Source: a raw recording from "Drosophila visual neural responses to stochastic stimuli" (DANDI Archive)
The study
The authors image neurons of the motion-detection circuit in the optic lobe of living fruit flies during visual stimulation. They alter ion channel expression in single cell types to ask how the timing of excitatory and inhibitory inputs sets the speed tuning of motion detection.

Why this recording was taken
It belongs to a set comparing Tm3 neurons, excitatory medulla inputs to the direction-selective T4 cells, in manipulated and control flies. This female fly has RNAi against the potassium channel slowpoke in Tm3. Tm3 axons carry GCaMP6f (grey, brighter when calcium rises), imaged by two-photon at 930 nm. One panel; 195 frames over 0 to 59.69 s, each averaging 4 raw frames (about 0.31 s at the stated 13 Hz; the file's series header says 3 Hz, taken to be an error), so faster changes are blurred. The clip is raw frames 363-1142 of 11577. The stimulus shown is not stored and scale is not recorded. Frames appear already motion-corrected, so black margins and jumps can occur; 11 raw frames were moved back. Contrast is fixed within this movie, so brightness cannot be compared between movies. Horizontal stripes or uniform flicker are probably stray stimulus light. The picture may be rotated or mirrored.

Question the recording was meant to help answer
How does calcium in Tm3 axons vary over time during visual stimulation when slowpoke is targeted in these cells?

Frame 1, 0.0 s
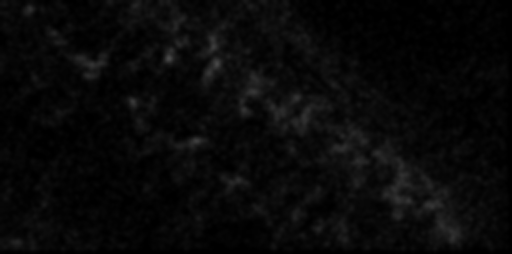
Tm3 neurons are columnar cells of the fly's medulla and part of the ON pathway, which reports brightening. From other work, light reduces glutamate release from the lamina neuron L1, relieving inhibition through a glutamate-gated chloride channel; Tm3's ON response also depends on GABA-mediated inhibition elsewhere in the network, so it is not set at the L1 synapse alone (PMC6845231). Tm3 then depolarizes, calcium enters its terminals, and acetylcholine release excites T4 dendrites in medulla layer 10 (PMC5435463). T4 compares this input with differently timed excitation and inhibition from neighbouring columns to compute motion direction, so the kinetics of Tm3 matter. Slowpoke is a BK potassium channel opened jointly by depolarization and calcium, normally helping to repolarize the membrane. Knocking it down could therefore prolong or enlarge calcium signals, although compensation by other channels could alter that outcome.

At this moment the Tm3 axons appear to be at low calcium: GCaMP6f is dim throughout, with no strongly active terminal. The patchy signal along an oblique band probably marks arbors of many columns in one medulla layer, while the isolated patches to one side of it may be processes cut at other depths. The nearly signal-free region on the band's other side contains little labelled Tm3 arbor. One frame cannot separate resting calcium from differences in indicator level or arbor density, nor establish a knockdown effect.

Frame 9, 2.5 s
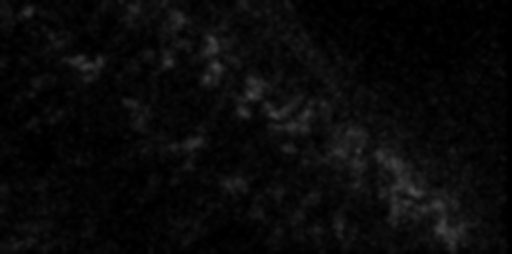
The Tm3 axons fired one fast, nearly synchronous calcium transient, probably to a field-wide light step lasting about 2 s. A uniform glow, seen even where there is no labelled tissue, switches on by 0.3 s, stays level to about 1.8 s and is gone by 2.5 s; it is probably stray stimulus light. GCaMP6f jumped with its onset along the whole band and in the separate patches. The far end was already saturating at 0.3 s, while the patches and the band's patch-side end peaked at 0.6 s. Signal fell sharply by 0.9 s and was mostly gone by 1.2 s, while the glow persisted. The fall is therefore probably adaptation of Tm3 to steady light as well as calcium extrusion, as in other work where Tm3 answers long ON flashes transiently (PMC6845231).

Adaptation was uneven: allowing for the glow, patch-side arbors were back near rest by about 1.5 s, but a short stretch of arbor near the strongest responders stayed at roughly twice its resting signal to 2.2 s and dropped with the light. Those columns probably carried a sustained response, although a small focus shift could contribute. The glow is far too weak to explain the peak. Without a control, the decay cannot be attributed to slowpoke loss.

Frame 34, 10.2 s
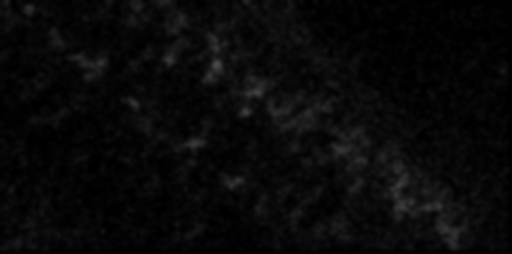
The Tm3 axons stayed at low calcium, with no second field-wide transient like the first between 2.5 and 10.2 s. The only consistent change is the end of the earlier recovery: GCaMP6f in the strongly responding far end of the band was still slightly raised at 2.5 s, was close to rest by 2.8 s and then held level. This short tail probably combines the last calcium extrusion with the indicator's own unbinding after the light ended, though a small focus shift could mimic it. Later differences between patches are no larger than frame-to-frame noise.

The quiet suggests that these columns received little effective ON drive, and the whole-field glow that accompanied the first response also stayed off. In other work Tm3 responds transiently to ON flashes (PMC6845231), so steady light could leave it near baseline too. Targeting slowpoke has not produced obvious sustained calcium elevation or repeated synchronous activity here, but the knockdown's strength is unknown, and weak responses could be missed.

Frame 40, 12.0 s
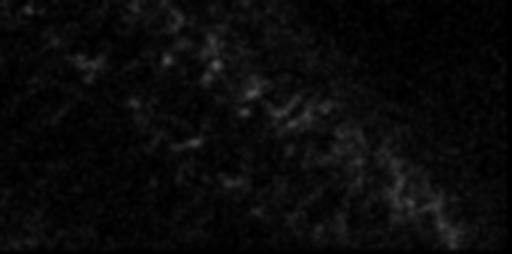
The Tm3 axons remained near low calcium from 10.2 to 12.0 s, with no transient in the band as a whole or in any separate patch. The one local exception is the outermost far-end arbor, where GCaMP6f rose by about a third at 11.7 s and fell back most of the way at 12.0 s. It could be a brief, weak calcium entry, though tissue movement is also possible. Other small changes reversed from one frame to the next and did not spread along the band or travel from column to column, so photon noise and small movements explain them better than signaling.

From about 11.4 s a very faint glow appeared over the whole field, including places without labelled tissue. It is probably stray light, so a new stimulus may have come on without yet driving these columns strongly.

The continued quiet strengthens the view that the first transient depended on a particular visual input, rather than on spontaneous rhythmic firing in slowpoke-targeted cells. It does not reveal how well these axons repolarize, because that can be judged only when they are driven.

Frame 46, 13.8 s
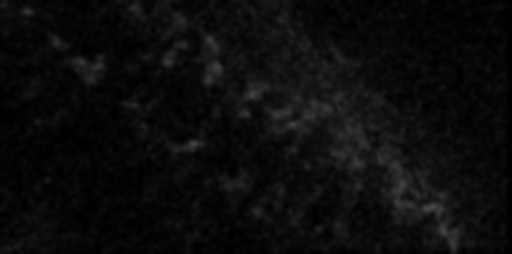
Tm3 axons at the band's far end fired a strong local calcium transient, and activity then spread to neighbouring columns. GCaMP6f rose sharply there by 12.3 s and stayed very bright at 12.6 s. Adjacent arbors followed at 12.6 to 12.9 s, and a patch nearer mid-band was prominent at 13.2 s, though weaker. Because medulla columns map neighbouring points in visual space, this sequence probably reflects a bright edge or object crossing the field, although staggered response delays could also produce it. The separate patches held steady, which argues against a whole-field focus shift and contrasts with the near-synchronous first response.

Thin, straight processes along the band's edge also brightened briefly, with their bright segment shifting away from the far end; they may be neurites serving other columns.

By 13.8 s most calcium had cleared, leaving a faint glow along the band. These slowpoke-targeted axons can therefore still recover within about a second, but clipping at the peak and the lack of a control prevent judging whether decay is slowed.

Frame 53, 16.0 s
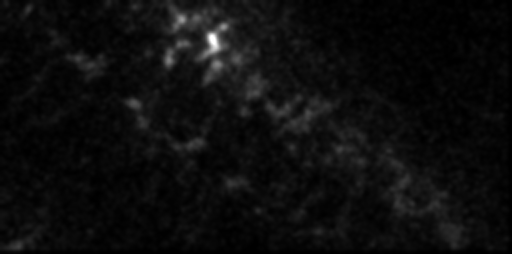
Tm3 axons at the end of the band beside the separate patches have just begun a new local calcium response. One arbor jumped from near baseline at 15.7 s to the brightest structure in the field by 16.0 s, and its close neighbours about doubled. The patch-side part of a curved process beside the band doubled too, and a process at the tissue's corner began to rise, so these neurites probably share the arbors' visual input. The far end stayed at rest. The sharp onset suggests depolarization opening calcium channels, which should raise acetylcholine release onto local T4 dendrites.

The drive may be the feature that excited the far end 3.7 s earlier, now reaching columns at the opposite end, although a separate local brightening is possible. Calcium in the band had cleared by about 14.5 s, but a faint whole-field glow that came on before the far-end wave held nearly level through 15.7 s. It is probably stray light, which would mean the stimulus was still present. Mid-band columns between the two ends showed only a faint rise, so continuous travel was not seen.

Only the onset is visible so far, so slowpoke's influence on recovery cannot be judged.

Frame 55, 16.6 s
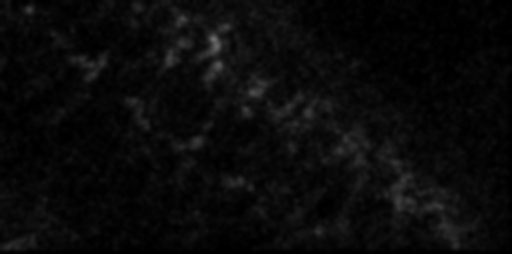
The Tm3 arbor that had just responded is already clearing its calcium, so 16.0 s was at or near the peak of a brief, local transient. GCaMP6f in its brightest part fell by 16.3 s, while its side branch and a close neighbour nearly held. All of them then dropped sharply by 16.6 s, leaving the responding arbor only modestly above its surroundings. The corner process peaked one step later, at 16.3 s, about three times its resting signal, and also fell by 16.6 s. The lag could reflect a visual feature reaching the corner process later, slower calcium entry there, or a small focus shift.

No successive columns of the band fired between these frames, unlike the sequence near 12.3 to 13.2 s. The faint whole-field glow began to fall over the same moments, so the stimulus was probably ending.

Most of the fall took about 0.6 s, close to what GCaMP6f's own unbinding allows. Extrusion therefore seems brisk despite slowpoke targeting, but a modest slowing could be hidden without a control.

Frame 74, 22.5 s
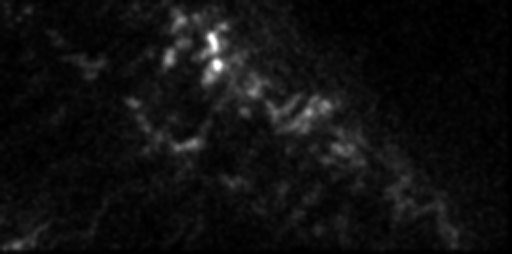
Tm3 axons have begun another calcium response, recruiting many more columns than the one at 16.0 s. The corner process rose first, at 22.2 s, while the band was still at rest; by 22.5 s GCaMP6f was strongest in the arbor that responded at 16.0 s and in its close neighbour, more moderate through mid-band, and little changed at the far end. At 16 s the corner process had peaked after those arbors, so the order at this end is now reversed. This fits a bright feature entering from the patch side, though the columns of the band itself rose within one step and their order is unresolved.

Curved processes beside the band brightened with them, as they did around 16 s, so they probably share input with these columns, though a small tissue shift could contribute. The nearest separate patch did not rise, arguing against a general brightness artifact.

Before this, the earlier responder was near baseline by 17.5 s and stayed quiet for more than four seconds. Slowpoke-targeted axons can thus recover and be strongly driven again, although the brightest spots are clipped.

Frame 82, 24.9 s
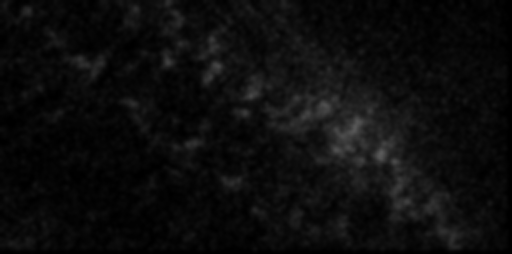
Tm3 axons cleared the broad calcium response and then began a weaker one in different columns. GCaMP6f stayed high at 22.8 s in the strongest arbor, while its close neighbour was already falling. Both had dropped steeply by 23.4 s, along with mid-band and the curved processes, and were near baseline by 23.7 s. This second full recovery within about a second again argues against calcium becoming trapped at a high level after slowpoke targeting, though a modest slowing remains possible.

From 24.6 s, signal rose faintly and diffusely in mid-band, then by 24.9 s strengthened in arbors nearer the far end. The earlier responders and the separate patches stayed dim, so ON drive has probably moved to another part of the visual field. The shift along the band could reflect a moving edge, but two time points cannot establish direction. A haze spreading beyond the band suggests that some of the rise comes from active arbors out of focus, or from stray light.

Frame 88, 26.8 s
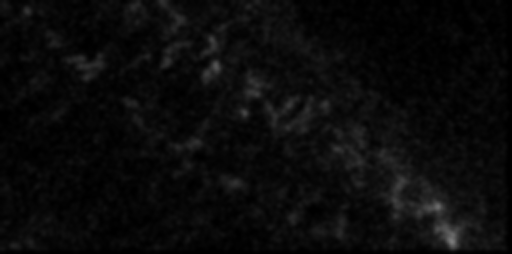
Tm3 axons carried the response that began in mid-band through to the far end, each group of columns firing and then clearing in turn. GCaMP6f peaked in arbors just beyond mid-band at 25.2 s, in the next group at 25.5 s and at the very end by 25.8 to 26.2 s, while the first arbors were already dim by 25.5 s. This settles the direction left open at 24.9 s, and it is opposite to the sequence at 12.3 to 13.2 s. Fixed response delays should not reverse, so a bright edge or object crossing these columns' receptive fields is now the better explanation for both.

The far end fired 3.3 to 3.7 s after the patch-side arbors at 22.5 s, about the 3.7 s that separated those two ends in the opposite order at 12.3 and 16.0 s. One feature probably swept across in each case, although mid-band fired with the patch-side arbors as well as during the later wave.

Activity along the thin edge processes also shifted toward the far end, so these neurites probably have retinotopic inputs of their own. The separate patches stayed quiet.

The arbors saturated at 25.5 s were largely clear by 26.5 s, and only slight residual calcium remains at the end. Recovery is again about a second, but clipping and the missing control still prevent isolating slowpoke's effect.

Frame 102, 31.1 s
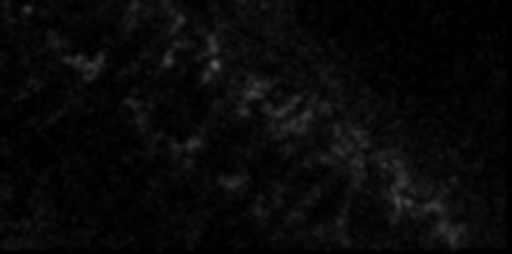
The Tm3 axons finished clearing the travelling response and then rested at low calcium. GCaMP6f was still raised in the last arbors at the far end at 26.8 s, but fell close to the level of neighbouring columns by 27.4 s and stayed nearly flat to 31.1 s. The last columns to fire were also the last to recover, as expected if each column's calcium entry and extrusion follow its own visual input in turn.

No new transient appears in the band, the curved processes or the separate patches at the moments sampled. Small changes in sharpness reverse between frames and probably reflect noise or slight tissue movement. The pause resembles the earlier quiet stretches, so it is probably a gap in effective ON drive, perhaps between stimulus presentations.

After strong, saturating activity, these slowpoke-targeted axons show no obvious after-discharge or lasting calcium elevation, though brief or weak events could be missed.

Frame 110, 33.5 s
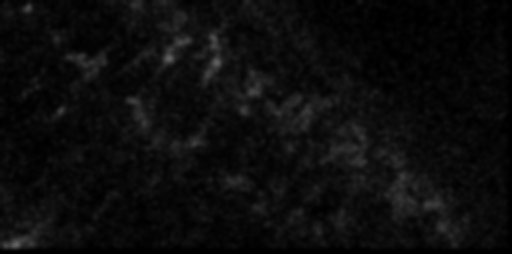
Tm3 axons carried another sequential calcium response, starting at the far end and reaching mid-band about a second later. GCaMP6f jumped to saturation in the far-end arbors between 31.1 and 31.4 s. Unlike the column-by-column waves at 12 and 25 s, the whole far-end stretch rose within this one step, with a weaker rise toward mid-band, and had largely fallen by 32.0 s. Mid-band arbors and a group of processes beside them then brightened at 32.3 to 32.6 s, much less strongly, and were nearly clear by 33.2 s. The far-end-first order resembles 12.3 s, but the near-simultaneous far-end onset and the gap before mid-band suggest a bright feature on a different path or orientation; separate local flashes could also produce it.

At 33.2 s the corner process became active and remains so, while by 33.5 s arbors at the opposite end of the band and a curved process rose slightly, probably continuing the sequence, though a small focus shift could contribute. Much of the far-end fall took only about 0.6 s, so slowpoke targeting did not prevent rapid clearance, though the saturated peak hides its full course.

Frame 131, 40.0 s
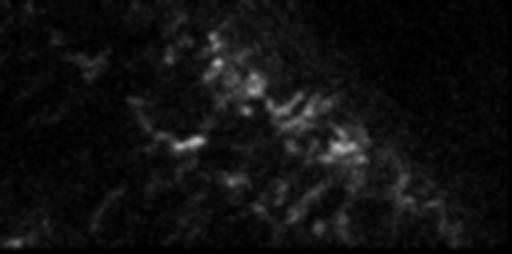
Tm3 axons spent about four seconds near baseline and then began a broad calcium response, barely visible at 39.7 s and strong by 40.0 s. GCaMP6f is now high through mid-band and clearly raised in arbors toward the end beside the separate patches. One segment of a curved process beside the band is among the brightest structures, and the corner process is active again. The far end looks crisper with little brightening and the separate patches stayed dim, so a slight focus change may contribute, but cannot account for so selective a rise. Visual drive therefore probably covers part of the field, in a pattern resembling 22.5 s. The order of recruitment is unresolved.

Beforehand, the corner process and patch-side arbors dimmed after 33.5 s and then rose weakly together once more at 34.5 s, a small second response in the same region, before reaching baseline by about 35.7 s. The two weak responses suggest brief repeated drive near the end of that sequence. Slowpoke-targeted Tm3 axons thus again stay quiet between responses yet remain readily recruited; recovery from this one is not yet visible.

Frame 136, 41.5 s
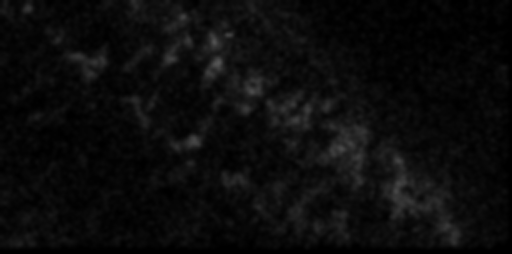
The Tm3 axons completed one travelling response and then fired a second in a partly different set of columns. Calcium moved from mid-band to the arbors beside the separate patches, which saturated GCaMP6f at 40.3 s as mid-band was already falling, settling the recruitment order left open at 40.0 s. Along the curved process, the strongest signal likewise moved toward the patches, supporting retinotopic input.

By 40.9 s the patch-side arbors had largely cleared, while the arbors of mid-band nearest the far end fired again, together with the next columns toward the far end and nearby neurites; the outermost far-end arbors rose only modestly. Mid-band thus responded twice within about a second, with a dip between at 40.6 s. The second response is not continued travel toward the patches; a second bright feature, another part of a moving pattern or a regional brightening probably drove it. Slight changes at 41.2 s in the earlier responders and a separate patch may reflect focus.

Most calcium was cleared by 41.5 s, leaving a faint residue between mid-band and the far end. Slowpoke-targeted axons thus still separate inputs less than a second apart in the same columns, though modest slowing cannot be excluded.

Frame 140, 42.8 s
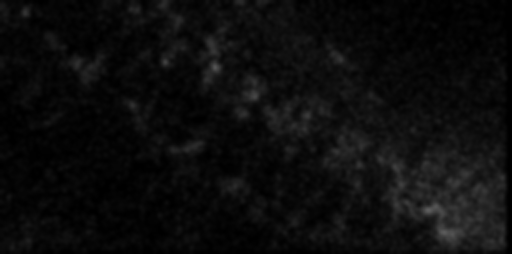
The Tm3 axons finished clearing the last response, and a new calcium rise is probably starting near the far end. The residual GCaMP6f signal in the arbors between mid-band and the far end faded to near baseline by about 42.2 s and stayed low at 42.5 s. By 42.8 s the last far-end arbors brightened modestly, while a much broader haze appeared over the normally dim tissue beside them.

Because the haze has little arbor structure and exceeds the local arbor rise in area, it probably comes largely from active Tm3 processes above or below the focal plane. Its confinement to one end argues against uniform stray light, though uneven light leakage or a focus change remains possible. A short process on the same dim side, nearer mid-band, also became visible, so that side is not entirely free of labelled neurites.

The separate patches and the opposite end stayed quiet, consistent with regional ON drive. With only the onset visible, neither travel direction nor slowpoke's influence on recovery can be judged.

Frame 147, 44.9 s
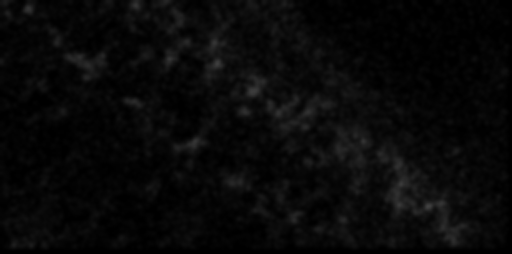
The Tm3 axons at the far end turned the weak onset at 42.8 s into a strong calcium transient, which spread along the band as far as the edge of mid-band and then cleared. GCaMP6f saturated in the far-end arbors at 43.1 s. Their neighbours toward mid-band were modest then and brightened clearly by 43.4 s, and the mid-band arbors nearest them briefly doubled at the same time. Activity along the thin edge processes also shifted away from the far end, as at 12.3 s. This is about as far as the 12.3 s wave travelled, so the bright feature probably strongly drives only these columns before its effect fades, though graded response delays remain possible. The tissue shifted sideways at 43.1 s, but the response persisted after realignment, so movement did not create it.

The haze beside the far end faded alongside the arbors, which fits active processes out of focus, although stimulus-linked stray light would behave similarly.

Most calcium was gone by 43.7 s in the columns near mid-band and by 44.0 s at the far end, and arbors were near baseline by 44.3 s. Clearance thus remains rapid despite slowpoke targeting, within the limits of clipping and no control.

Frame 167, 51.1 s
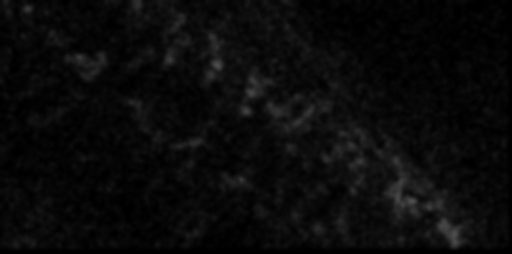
The Tm3 axons stayed at low calcium for about six seconds after the far-end response, with no clear transient in the band, the curved process or the separate patches up to 50.5 s. GCaMP6f in individual arbors varied slightly without a lasting trend or an orderly spread between columns, so noise and small tissue movements explain these changes better than signaling. This is another pause resembling those after earlier responses, probably a gap in effective ON drive.

At 50.8 s one group of far-end arbors rose by about half while its neighbours stayed at rest, and by 51.1 s this group was falling as the outermost arbors rose. So compact a change, moving between neighbours, is probably a weak calcium response starting in these columns, though a slight focus shift cannot be excluded. A faint whole-field glow also returned at about 50.5 to 50.8 s, as it did shortly before the 12.3 s wave, so a new stimulus has probably begun.

The slowpoke-targeted axons again showed no obvious after-discharge or lasting calcium elevation during the pause.

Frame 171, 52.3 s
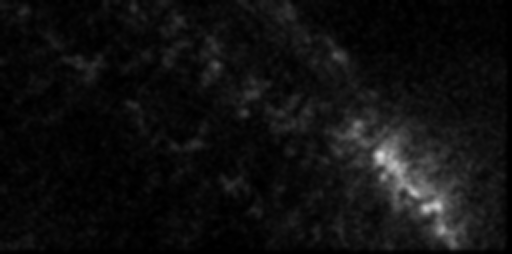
Tm3 axons are carrying another calcium wave from the far end toward mid-band, and it repeats the 12.3 s wave almost exactly, about 39 s later. GCaMP6f saturated in the outermost arbors by 51.4 s, the next arbors brightened at 51.7 s, and those beyond them at 52.0 s. By 52.3 s the outermost arbors had fallen steeply, the strongest signal lay at the wave's leading side, and mid-band arbors just ahead had about doubled. Each column is probably driven in turn by a bright feature crossing the visual field; the same columns firing in the same order at the same intervals argue that a repeated stimulus, not spontaneous activity, sets this timing.

The edge processes' bright segment also shifted away from the far end, again suggesting retinotopic input. Haze beside the active arbors probably comes from active processes out of focus, or from stray light.

The weak local rise at 50.8 to 51.1 s had faded in the inner arbors by 51.4 s, before the wave reached them, so it was a separate event rather than the wave's leading edge. Slowpoke-targeted terminals are already clearing calcium behind the wave, but saturation hides the early decay.

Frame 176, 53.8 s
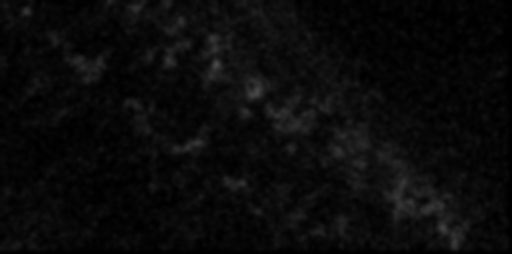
The Tm3 axons cleared the calcium wave as it reached the near edge of mid-band. GCaMP6f fell along the whole active stretch by 52.6 s, and the arbor at the leading side stayed brightest, as expected if it was recruited last. Even that arbor had lost most of its signal by 52.9 s. The mid-band arbors just ahead of it, about doubled at 52.3 s, then faded, and columns farther on hardly responded. The waves at 12.3 and 43 s faded at the same place, so this extent is probably a fixed property of the stimulus path or of these columns. The ON feature may have left their receptive fields; it need not have disappeared, because the faint whole-field glow persists at 53.8 s.

The edge processes and the nearby haze faded with the arbors, while a weak diffuse glow toward mid-band lingered to about 53.2 s, perhaps from out-of-focus processes or stray light. One ring-like mid-band arbor looks clearer at 53.8 s, but with several other arbors also crisper, focus is as likely as new activity.

Most of the visible fall again took about 0.6 s, so slowpoke-targeted terminals still clear calcium rapidly after strong drive, though modest slowing cannot be excluded without controls.

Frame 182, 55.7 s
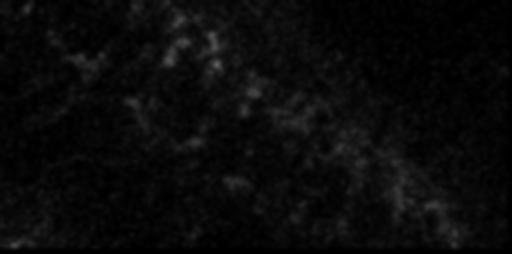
Tm3 axons at the end of the band beside the separate patches fired a brief, local calcium transient and had mostly cleared it by 55.7 s. Two neighbouring arbors jumped from near baseline at 54.8 s to very bright at 55.1 s. The one nearer mid-band was already falling at 55.4 s while its neighbour nearly held, then both dropped. This small lag hints at travel toward the patches, as at 40 s, but could also reflect different response kinetics.

The curved process lit mainly along its patch-side segment, and the corner process fired too. They were also active with these arbors around 16 and 40 s, so they probably share a region of visual space. Mid-band and the separate patches stayed quiet, arguing against a focus shift. The patch side fired 3.7 s after the far end, the same delay as between 12.3 and 16.0 s, and the faint whole-field glow persisted until it fired. One ON feature therefore probably drove both ends, with little effect on mid-band columns between, rather than two unrelated inputs.

The ring-like arbor from 53.8 s faded by 54.2 s without firing. Slowpoke-targeted terminals again recovered rapidly, though the sampling could hide modest slowing.

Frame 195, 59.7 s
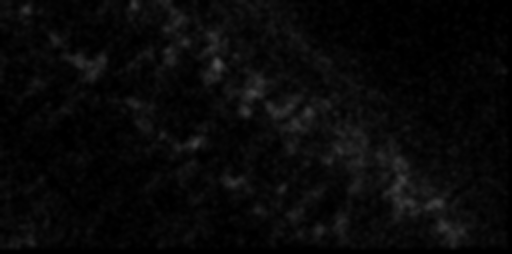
The Tm3 axons finished clearing the local response and then rested at low calcium for the last three seconds or so. GCaMP6f in the arbors beside the separate patches was still modestly raised at 55.7 s and had fallen close to the level of neighbouring columns by 56.3 s. The patch-side segment of the curved process dimmed with them, and the corner process faded by 56.9 s, again suggesting shared visual input. After that, single arbors flickered slightly without spreading to neighbours, so noise or small focus changes explain them better than signaling.

This looks like another gap in effective ON drive. Across the clip, slowpoke-targeted axons fired brief, mostly local or travelling transients in both directions along the band and returned to near baseline each time, with no obvious after-discharge. Whether BK loss enlarges or modestly prolongs these responses cannot be told without control flies, the stimulus record and unclipped peaks.

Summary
Tm3 neurons signal local brightening: relief from inhibition depolarizes them, calcium enters their terminals, and acetylcholine release excites T4, as known from other work. Here their axons mostly rested at low calcium, interrupted by brief responses. Nearly all visible columns fired together at 0.3–0.6 s, probably to a field-wide light step of about 2 s, and most of the signal fell while the light was still on. Five later groups of responses, each about 4 s long, came with a faint whole-field glow and were separated by quiet gaps. In the first (12.3–16.3 s), calcium travelled from the far end to the edge of mid-band, and the patch-side end fired 3.7 s after the far end. The second (22.2–26.2 s) ran in the reverse order. The third (31.4–33.5 s) went from the far end to mid-band and weakly to the patch side. The fourth (40.0–43.7 s) went from mid-band to the patch side, then mid-band again, then the far end. The fifth (51.4–55.4 s) repeated the first. Since medulla columns map visual space, moving bright features probably drove these sequences. Each time, terminals returned close to baseline, mostly within about a second.

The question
The movie answers this partly. Slowpoke-targeted Tm3 axons alternated between low calcium and fast transients that were synchronous, local or travelling. The 0.0, 31.1, 44.9 and 59.7 s frames show similar quiet states, and 16.0 s shows a strong response limited to a few columns; the sequences at 12.3–13.2, 24.6–26.5 and 51.4–52.9 s show the travelling pattern. The response repeats column by column after 39.1 s, so its timing is probably set by the stimulus. Terminals recovered repeatedly, without obvious after-discharge or lasting calcium elevation. The movie cannot show whether slowpoke knockdown changes amplitude or timing: it has no control, knockdown strength and stimulus are unknown, peaks saturate, and averaging plus GCaMP6f kinetics blur fast differences.

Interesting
First, the separate patches joined the first response but stayed largely silent later. They may belong to columns viewing space the later features missed, or to a differently responding compartment. I am moderately sure of the pattern, unsure of the cause; receptive-field mapping with volumetric imaging would test it.

Second, bright segments moved along the thin edge processes, and the curved process lit segment by segment, in step with neighbouring columns. These could be several retinotopically driven neurites overlapping, or isolated calcium domains within one neurite. The first is likelier; sparse labelling of single Tm3 cells would distinguish them.

Third, the far-end waves at 12.3, 43 and 51.4 s all faded at the same place, the near edge of mid-band, although mid-band fired strongly at 22.5, 32.5 and 40–41 s. The feature may take a different path in each sweep, or surround inhibition may limit recruitment. I am fairly sure of the shared extent, but only guessing why. Repeating identical bars of varied direction and length, with the stimulus recorded, would separate visual from circuit causes.

